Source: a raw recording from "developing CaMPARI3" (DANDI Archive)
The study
CaMPARI is a fluorescent calcium sensor that violet light converts permanently from green to red while calcium is high. It also dims reversibly on binding calcium, the opposite sign to GCaMP. To develop CaMPARI3, CaMPARI1 and candidate variants were expressed in mice with viral vectors and compared by two-photon imaging of visual cortex.

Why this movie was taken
It is one of many recordings for comparing variants. Living mouse phpV8-3 (P60, sex not recorded) expresses CaMPARI1 variant 8 after retro-orbital injection of a PHP.N-capsid virus. Visual cortex, 165 µm deep by the recording's name, 950 nm excitation, during visual stimulation (type and timing not stored). Left: fluorescence; active neurons should darken. Right: same area, fall below each pixel's 85th percentile in noise units (1 black, 10 white), so dimming is white. Clip 0 to 59.6 s, 150 frames 0.4 s apart, each averaging 12 raw frames (5548-7347 of 9640), smoothed. It is a 172x172 px crop of a 512x512 field, enlarged 2-fold; scale not recorded. Crop and excerpt were chosen using the authors' traces, not at random. Motion and bleaching are uncorrected; faint flickering mottle is noise, and movement, stray light or vessel shadows can also show.

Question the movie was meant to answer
Does the sensor's fluorescence change in individual cells during visual stimulation, and if so where, when and how much?

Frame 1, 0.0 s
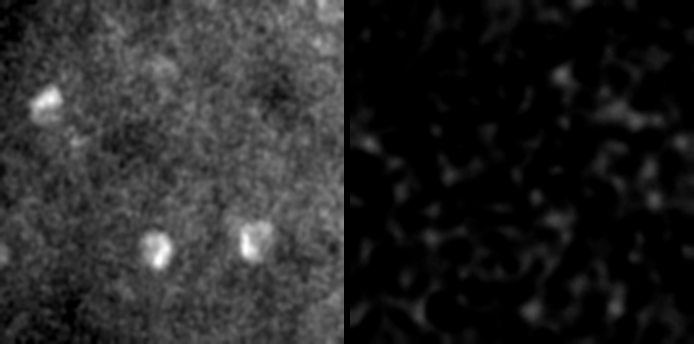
These are cells in the upper layers of living mouse visual cortex, probably layer 2/3 neurons given the depth. Three bright cell bodies stand out, two near each other and a third farther off, in a dimmer felt of neuropil: the axons, dendrites and out-of-focus processes that also carry sensor. So few bright cells suggests that the virus left most somata with little CaMPARI. Their uneven brightness may reflect sensor kept out of the nucleus, though noise could also do this.

When visual input drives a neuron to spike, voltage-gated channels admit calcium. In CaMPARI, calcium binds the calmodulin part and this alters the attached fluorophore, so green emission falls. It recovers as pumps and exchangers clear the calcium and the sensor releases it, a step known to be slow in CaMPARI1 (PMC6202339). No violet light is mentioned for this recording, so reversible dimming is the readout, and the test is whether variant 8 reports it in single cells.

At this moment the three somata are bright and none coincides with a strong patch in the dimming map, which holds only weak, scattered mottle like noise. They are therefore near their own bright levels, consistent with low calcium and little firing, although weak activity could hide below the noise. Whether a stimulus is on is unknown.

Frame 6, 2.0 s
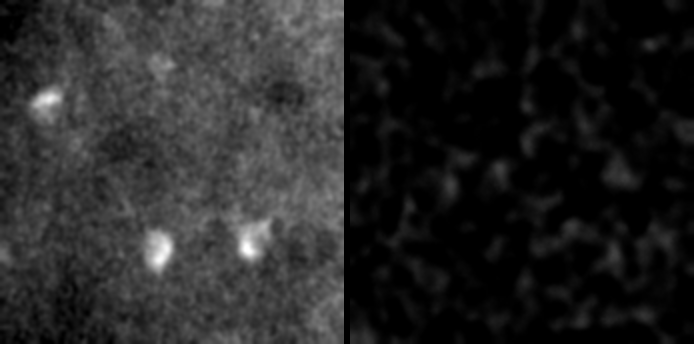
The three neurons give no convincing calcium response over these two seconds, though two of them dim a little. The forked neuron, the member of the pair that tapers at one end, loses about 5% of its brightness above the neuropil by 1.6 to 2.0 s, and a patch covers much of its soma in the dimming map. That patch runs on into neuropil and is no stronger than the strongest mottle. The farther neuron falls by more than a tenth from its bright start, but it leaves almost no patch because it is only returning to its usual level. The ring-shaped neuron stays level.

Outlines change as well. The farther cell looks more compact, the taper of the forked neuron may lead toward the base of a dendrite, and a small spot near the farther cell fades. Such gradual changes in several structures probably come from a slight tissue shift that moves the optical section through them. Weak firing in the forked neuron remains possible, but it cannot be told from that shift.

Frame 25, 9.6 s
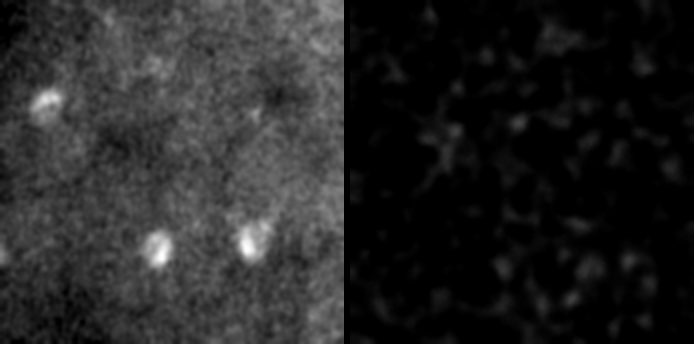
The three neurons remain near their low-calcium levels from 2.0 to 9.6 s, with no sustained response. None fills with a lasting patch in the dimming map. Weak patches touch the farther and ring-shaped somata near 2.8 s and clear within about a second, while the cells dip by only some 5%.

The whole field does change. It brightens within about a second from 3.6 s, stays bright to about 7.2 s, then falls back by 8.0 s, and the dimming mottle is sparsest near 6.4 s. The rise is about equal over dark gaps and over bright neuropil. Calcium or blood volume should change bright regions more than dark ones, so light added evenly to the image, perhaps from the stimulus display, is the likelier cause.

The ring-shaped neuron repeatedly shows a bright rim around a dimmer interior, which makes nuclear exclusion of the sensor more likely than noise. The forked neuron's tapered end also persists, so it is probably part of that cell, perhaps a dendrite base.

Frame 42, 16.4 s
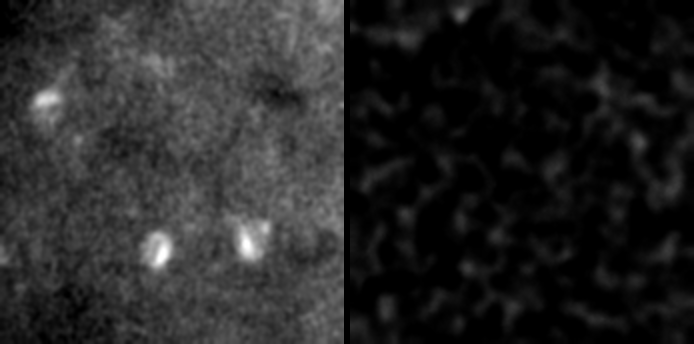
The three neurons still give no calcium response through 16.4 s. The nearest candidate is a patch on one edge of the ring-shaped neuron, clearest at 10.0 s. That soma is displaced toward the opposite side at the same moment and the rest of it stays bright, so movement explains the patch. Another faint patch holds its place in the neuropil from 10.8 to 12.0 s and is gone by 12.8 s. It could be a brief local calcium rise in processes, but it matches no visible soma and barely exceeds the noise.

The field brightens again as a step, up near 12.0 s and down near 15.6 s, about 8 s after the first. The mottle nearly vanishes around 14.0 s and is back across the field by 16.4 s. Dark gaps and bright neuropil again gain by the same amount. Such a repeat argues against steady bleaching and fits timed light better than a change in the tissue.

The forked neuron now shows two short projections from the same end of its soma, probably dendrite bases. A faint process also appears beside the farther cell at 16.4 s, probably because the focus shifted slightly.

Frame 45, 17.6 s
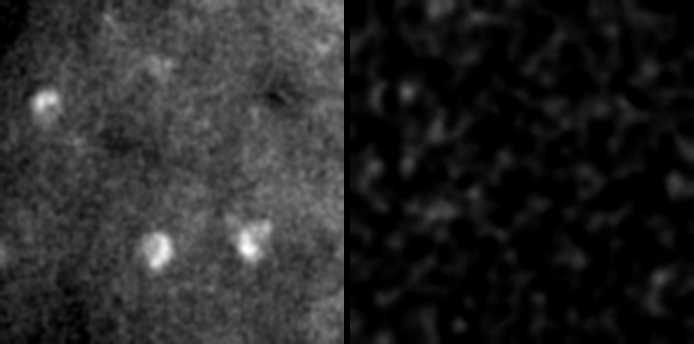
The farther neuron shows dimming on two of its edges, but it looks more like tissue movement than a calcium rise. From 17.2 s, two weak patches flank its soma, a crescent on one side and a slightly stronger spot on the other, and both are clearer at 17.6 s. The cell body between them stays bright. Calcium entering during a burst of spikes should dim sensor throughout the cytoplasm, not just at two opposite edges.

Over the same second the soma narrows and its faint process fades, while the paired cells also change outline, one with a clearer rim and the other with more distinct projections. A small shift of the optical section would explain all of this, though a weak local calcium rise at the cell's edge cannot be excluded.

The paired neurons show no dimming beyond the mottle. A faint elongated patch persists in the neuropil from about 16.8 s, but it matches no soma and is too weak to call activity.

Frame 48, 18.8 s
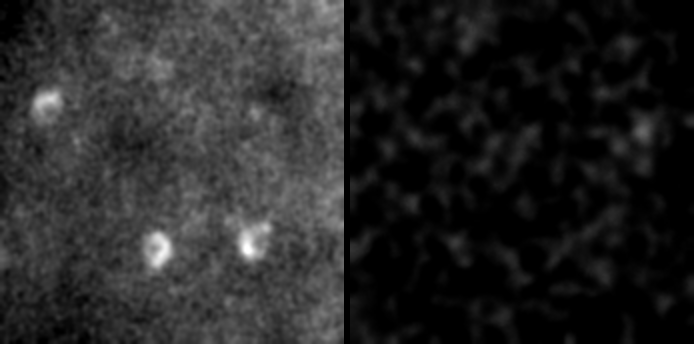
The farther neuron's edge signal fades without becoming a calcium response. Both flanking patches weaken by 18.0 s, and by 18.8 s only weak dimming remains there, while the soma keeps its brightness above the neuropil. Calcium clearance could also end a signal within about a second, but two opposite edges fading around a bright cell body still fit a small tissue movement better.

The same cell now shows a bright cap over a dimmer centre. The ring-shaped neuron shows a more complete ring: its centre has lost about a tenth of its brightness while its rim has hardly changed, and weak dimming lies over the centre. Calcium should dim the whole cytoplasm, so this is probably the section passing nearer a sensor-poor nucleus. The forked neuron is about 5% dimmer under a weak patch, no more than at its earlier low points.

The elongated neuropil patch seen earlier also disperses. By 18.8 s a slightly stronger spot stands beside a dark area in the neuropil, possibly a vessel or an unlabelled soma. It matches no bright cell, and a shifting edge or noise could produce it.

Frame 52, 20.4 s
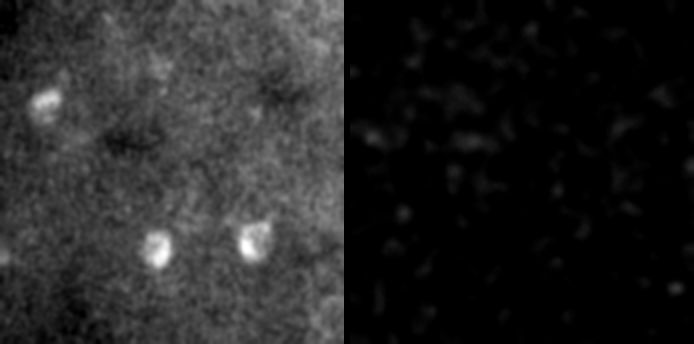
No neuron reports a calcium rise as the whole field steps up in brightness for a third time. The dimming mottle thins across the field from 19.2 s and is sparse by 20.4 s, the step centring near 20 s, about 8 s after the one near 12 s and 16 s after the first. A third repeat at an even interval fits an external timer, such as the stimulus display, better than wandering focus or blood volume.

The ring-shaped neuron's dim centre fills in while its rim stays bright, and the weak dimming over that centre clears. Since the rim had not dimmed with the centre, this is probably the section leaving the sensor-poor nucleus rather than recovery from calcium. The forked neuron's centre brightens too.

A triangular neuropil patch appears at 19.2 s and largely fades by 20.0 s. It could be a brief calcium rise in processes, but it matches no soma and is weak. A later faint patch lies on an elongated dark gap that has sharpened, possibly a vessel, so shadow or movement explains it better. Another sits just outside the farther neuron, whose soma stays bright.

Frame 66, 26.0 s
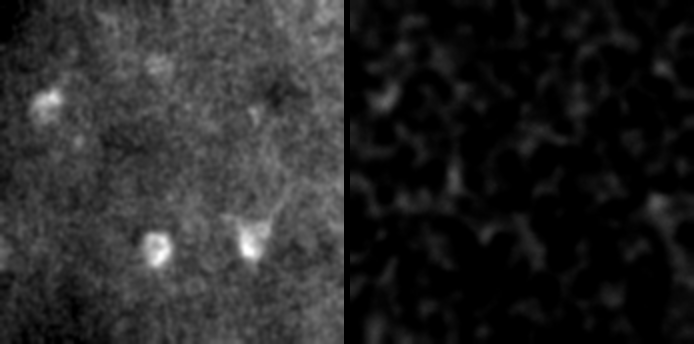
The three neurons still show no convincing calcium response. The field is brightest, with the sparsest mottle, at 22.0 s and drops sharply between 22.8 and 23.6 s before sinking a little further to 26.0 s. The bright spell thus lasts about as long as the two before it, and the sharp fall, like the sharp rises, fits light switched on and off rather than slow drift in focus or blood volume.

The farther neuron brightens by about a tenth near 21.2 s, then falls some 5 to 7% below its usual level near 23 s and recovers. It gains a patch on one edge at 24.0 s and a stronger crescent there by 26.0 s. Its cap stays bright but sits farther from that edge, so the cell has probably shifted in the section, although a weak local calcium rise remains possible. Both paired somata stay bright and mostly free of dimming.

One paired neuron now shows a clear forked outline, with a thin process running from one fork into the neuropil. This supports the earlier reading of the projections as dendrite bases. The process probably came into focus rather than grew, since new dendrites do not form this fast.

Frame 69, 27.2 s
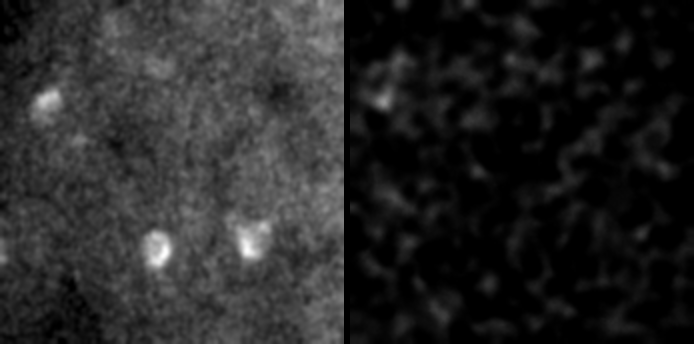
The farther neuron dims as a whole, its strongest cell-linked change so far, but tissue movement remains a good explanation. Its brightness above the neuropil drops by about 9 to 12% at 26.8 s, in its upper and lower halves alike, and dimming covers the soma while staying strongest at one edge, as a crescent that narrows to a spot. A burst of spikes raising calcium across the cytoplasm could do this. The lopsided peak, however, fits the cell sliding sideways in the section, and it had already shifted away from that edge by 26.0 s. A weaker patch extends past the cell into neuropil.

Other cells support a shift of the section. The forked neuron's thin process fades by 26.8 s and is lost by 27.2 s, too fast for retraction, so it probably left focus. A small neuropil structure near the dark gap also dulls. Both paired somata stay bright without a patch beyond the mottle, consistent with low calcium, and the elongated neuropil patch fades after 26.4 s.

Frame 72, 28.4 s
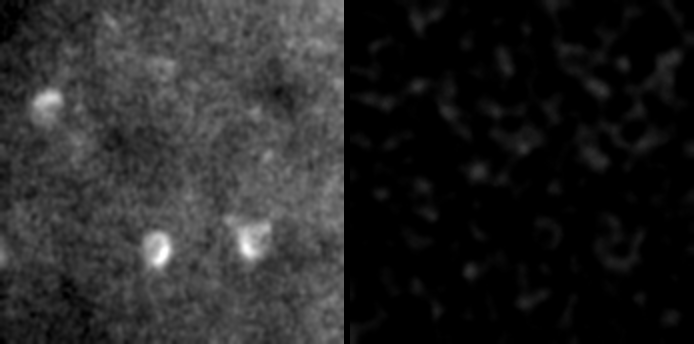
The farther neuron recovers from its dimming within about a second and a half. The spot at its edge weakens through 28.0 s and is nearly gone by 28.4 s, when the soma is back near its usual brightness with a bright cap over a dimmer body. Calcium clearance could take about this long, although CaMPARI1 is known to release calcium slowly (PMC6202339). The returning cap shape favours the section sliding back.

The forked neuron moves sideways at the same time, most at 28.0 s, and is about 6% dimmer from 27.6 to 28.4 s. A faint arc beside it lies mostly in neuropil, as a displaced edge would, so this is more likely movement than firing. Its second prong also sharpens. The ring-shaped soma is only slightly duller.

The whole field steps up again near 28.0 s, and the mottle is sparse by 28.4 s. The steps have come at about 4, 12, 20 and 28 s, an 8 s spacing steadier than spontaneous vessel oscillations would be expected to keep. A small neuropil spot persists throughout, possibly active processes, but it matches no soma.

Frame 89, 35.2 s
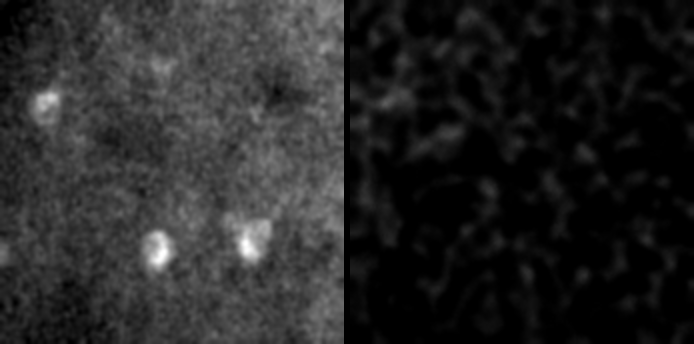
The farther neuron begins a new dimming that reaches its whole soma. It is near its usual brightness until 34.0 s, then about 9% below it by 34.8 to 35.2 s, with the upper half down about 15% and the lower half about 10%. A patch lies over the upper part, where the bright cap has dulled and left an uneven rim around a darker centre, and weaker dimming covers the rest. A modest calcium rise is therefore possible, but the changed outline also suits a shift of the section. A second patch lies in nearby neuropil, where a small spot seen at 34.0 s has faded, which also suggests local movement.

The field stays bright until about 31.2 s and drops at about 31.6 s, so this bright spell lasted nearly 4 s and the 8 s rhythm holds. The farther neuron's decline begins in the dim half of that rhythm.

Both paired somata stay bright apart from a brief patch on the edge of the ring-shaped cell near 30.0 s, when it is displaced, and the forked dendrite bases persist.

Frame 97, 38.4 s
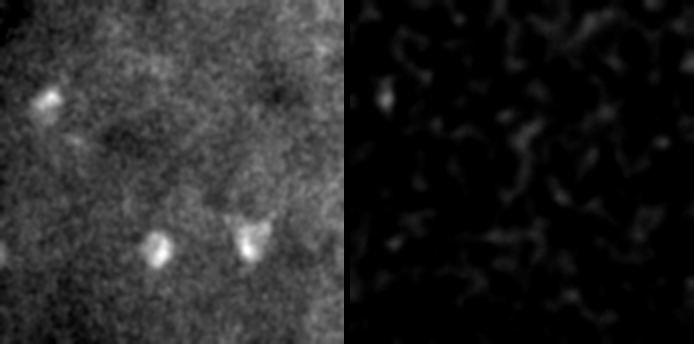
The farther neuron now gives the best candidate for a calcium response so far, and the ring-shaped neuron follows with a weaker one. By 36.4 to 36.8 s the farther soma is about 20% below its usual brightness above nearby neuropil. Its upper half loses about 28% and its lower half about 18%, and the bright cap is gone. If spikes admitted calcium here, this is the dimming variant 8 should show. The cap is bright again by 38.0 s, leaving a spot on one flank.

As it recovers, the ring-shaped neuron loses about 11% at 37.6 s. A weak patch fills its soma, rim and centre together, through 38.0 s, then breaks up. The forked neuron stays level.

Shared input could drive two cells within a second of each other, but a tilting or sinking section could also pass through both. A small neuropil structure beside the farther cell dims and returns in step with it. A sideways slide alone is unlikely, because a wider area around the farther soma darkens too. The return within 1.2 s is quick for a sensor family in which CaMPARI1 releases calcium slowly (PMC6202339), though variant 8's speed is not given. The field brightens at about 36.0 s, on the 8 s rhythm, while the farther cell is still darkening.

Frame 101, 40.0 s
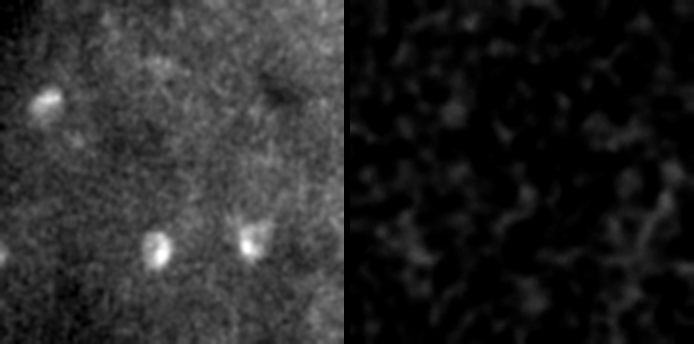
The farther neuron is back at its bright, low-calcium level. Most of its brightness had returned by 38.0 s, and only the spot on its flank lingers, weakening by 39.2 s and lost in the mottle by 40.0 s. A soma that recovers while one edge stays dim suits a section sliding back better than slow, cell-wide calcium extrusion, though neither is excluded. The ring-shaped neuron also climbs back to its usual brightness by 40.0 s. The small neuropil structure beside the farther cell dulls again while the soma stays bright, which weakens the idea that it is a dendrite sharing the soma's calcium.

The field drops at about 39.6 s, 8 s after the last drop. As it dims, a thin, branched patch forms in neuropil beside the forked neuron and lasts from 39.6 to 40.0 s. It could be active processes, a capillary's changing shadow or movement, and it remains weak. One of the neuron's prongs also dulls under a faint patch, and the whole cell dips by about 5%, probably through a slight focus shift rather than spiking.

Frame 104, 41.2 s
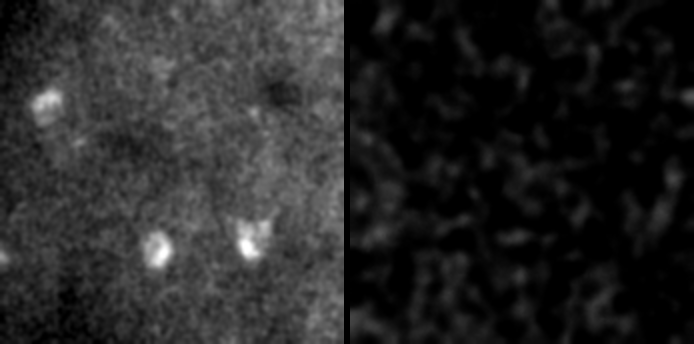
The three neurons remain near their bright, low-calcium levels, and none gives a convincing calcium response over this interval. The nearest candidate is the ring-shaped member of the pair: a weak, short patch forms by 40.8 s and is clearer at 41.2 s across one edge of its soma. The rest of the cell stays bright, so a slight outline shift explains this better than spiking, though a small local calcium rise cannot be excluded.

Movement of the section is again visible elsewhere. The forked neuron's dulled prong brightens by 40.8 s, the farther cell shows more of its dimmer body beneath the cap, and small neuropil structures beside that cell and near the dark gap sharpen. The gap itself becomes darker and rounder, perhaps a vessel or an unlabelled soma.

The thin neuropil patch beside the forked neuron weakens and breaks up but leaves fragments at 41.2 s. Another faint patch persists in neuropil away from any bright soma. Either could be active processes, but both remain close to the mottle.

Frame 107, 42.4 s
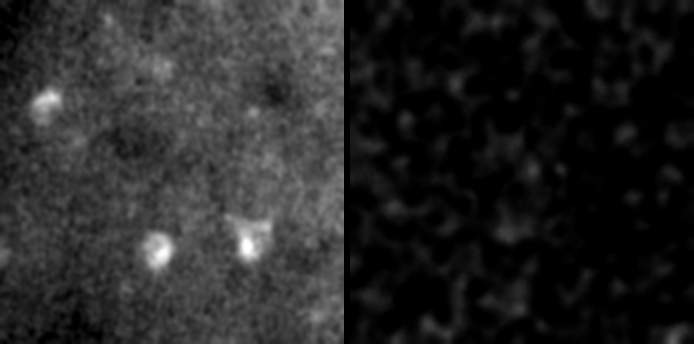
The three neurons still sit near their bright, low-calcium levels, and the latest candidate does not grow into a response. The weak patch on the edge of the ring-shaped neuron shrinks from a short band to a compact spot at the soma's margin by 42.0 to 42.4 s, while the cell body stays bright. Calcium entering with spikes should dim the whole cytoplasm, so a small shift of the soma's edge remains the better explanation.

Other structures support that. The forked neuron opens into a broader triangle with a thin process at one prong, without dimming over its soma, so more of its dendrite bases has probably come into focus. The farther neuron returns to its cap-over-dimmer-body outline with only a faint spot at its lower edge, and the small structure beside it fades.

The thin neuropil patch near the forked neuron disappears by 42.4 s. Another patch, present from 41.6 s, borders the elongated dark gap, which deepens, so shadow or movement could explain it as well as active processes.

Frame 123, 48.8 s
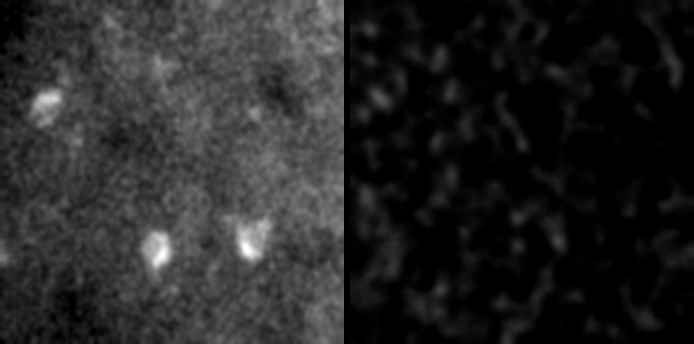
The farther neuron has another dimming episode, the second deepest so far, and this one comes with clear displacement. A patch along its upper margin at 43.6 s is clearest near 44.0 to 44.4 s and moves to one flank by 45.6 s. Weaker dimming covers the whole soma, which falls to about 12% below its usual brightness at 44.8 s in both halves, and it recovers by 46.4 s. The cell makes its largest shift of the clip so far at 44.0 s, toward the side opposite the patch, so movement probably explains much of this. A modest calcium rise is still possible. A new spot just outside the same flank at 48.8 s, with the soma bright, also favours movement. Dimming that returns with a shift makes the 36.8 s candidate less convincing.

The paired neurons show no calcium response. One regains its rim and then tapers, while the other's prongs narrow and reappear, probably through focus shifts.

The field is bright from about 44.0 to 47.6 s, with the mottle sparsest near 46 s, keeping the 8 s rhythm. Thin, curved patches at 48.8 s run through neuropil and could be processes or capillary edges, but remain weak.

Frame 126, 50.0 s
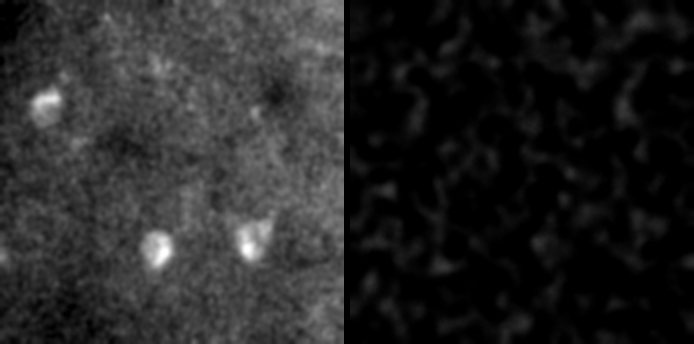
The farther neuron again returns to its bright, low-calcium level without its soma ever filling with dimming. The spot on its flank weakens at 49.2 s and is gone by 49.6 s, while the soma takes up its bright cap over a dimmer body. A fainter curved patch then appears in neuropil just beyond the opposite flank and lasts to 50.0 s. Dimming that leaves one side as another appears outside the other suits a small sideways or focal shift better than calcium clearance, though the second patch barely exceeds the mottle.

The paired neurons stay bright, with no sign of spiking. One looks fuller and rounder, and the other's thin process reappears at a prong, both probably from refocusing.

The curved neuropil patches of 48.8 s break up by 49.6 s, so neither marks a sustained response. A new patch lies on the edge of the dark gap as it deepens, where shadow or movement is as likely as active processes.

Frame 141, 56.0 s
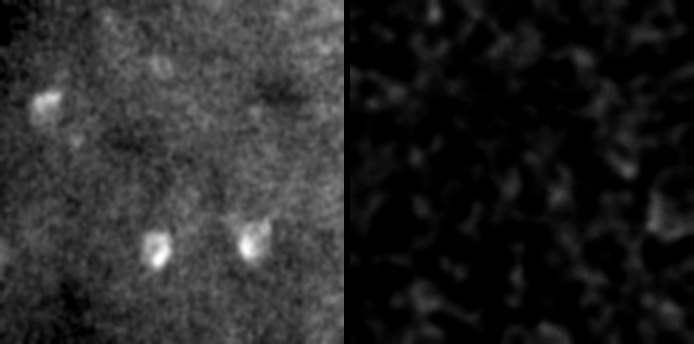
The field completes another bright spell while the three neurons give no convincing response. The mottle thins from about 50.4 s, is sparsest near 53.6 s, and builds again after a drop near 55.2 s. The rise is more gradual than before, but the drop falls on the same 8 s rhythm. Dark gaps and bright neuropil gain alike once more, so timed stray light still fits better than vessel-diameter changes or driven neuropil.

The farther neuron swings from about 12% above its usual level at 51.2 s to slightly below it at 52.4 s, brightens again, and dulls slightly by 56.0 s with a faint patch over its cap. No dip goes far below its usual level. The ring-shaped neuron loses about 6% near 52.4 s under a weak patch that covers most of its soma, then recovers by 53.6 s. That resembles a small calcium rise, but it is shallow and could be a focus shift. Its dim centre later shows without dimming, probably the nucleus in section, and the forked neuron stays near its usual brightness.

The strongest patches at 56.0 s lie in neuropil beyond the forked neuron. They appear only in this last frame and match no bright soma, so active processes, movement or a vessel shadow could each explain them.

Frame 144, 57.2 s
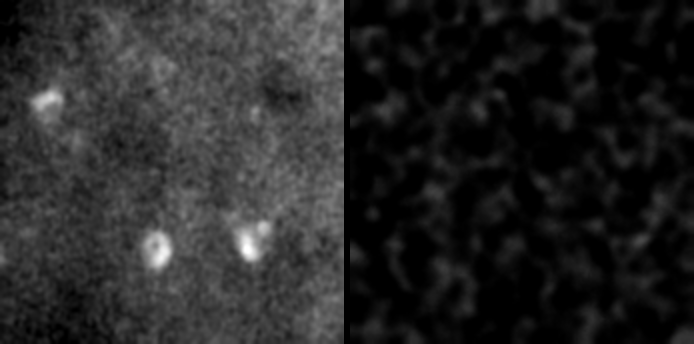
The field is in the dim half of its 8 s rhythm, and on top of it two neurons dim a little. The farther neuron falls to about 7% below its usual level by 57.2 s, with weak dimming over most of its soma, although its cap remains bright over a duller body. The ring-shaped neuron loses about 5% over the same second, and its rim looks more complete around a dim centre. Weak dimming covers rim and centre together, so the nucleus coming into section does not explain all of it. Both changes are small, and since outlines move at the same time, a focus shift is as likely as weak firing.

The stronger neuropil patches beyond the forked neuron weaken from 56.4 s and are lost in the mottle by 57.2 s. That brief life fits a small movement or local calcium change, but does not establish active processes.

The forked soma stays bright. One of its prongs now appears as a separate bright knob beside it, probably a dendrite base cut across as the focus shifts.

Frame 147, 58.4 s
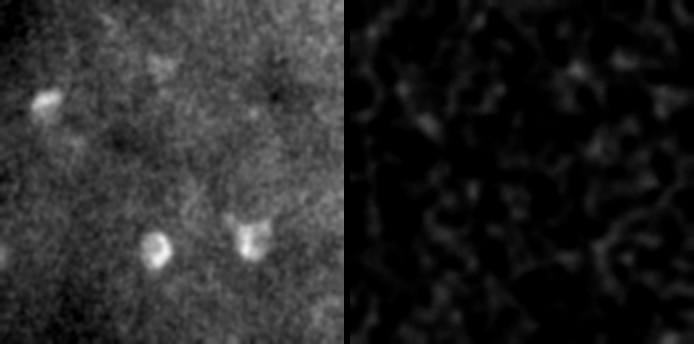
The farther neuron dips again, and the forked neuron gives a weak candidate just after it. At 57.6 s the farther soma is about 10% below its usual brightness, with dimming over all of it and its cap duller, and by 58.4 s it has mostly recovered. The cell had shifted in the section at 57.2 s, and small patches remain at its upper edge and in neuropil beside it near 58.0 s, so movement could explain this as well as a modest calcium rise.

By 58.4 s a thin, curved band of dimming crosses part of the forked soma and runs on into neuropil, where fragments were already visible from 57.6 s. The cell loses about 6% as its soma broadens and its brightest core softens, while the separate knob rejoins it as an open fork. A local calcium rise is possible, but the cell is also starting to slide sideways, and a focus shift through the dendrite bases explains the outline better. The ring-shaped neuron brightens back to its usual level and its centre partly fills in.

A compact neuropil patch near the dark gap persists from 57.6 to 58.4 s. It matches no bright soma, so active processes, shadow or movement remain possible.

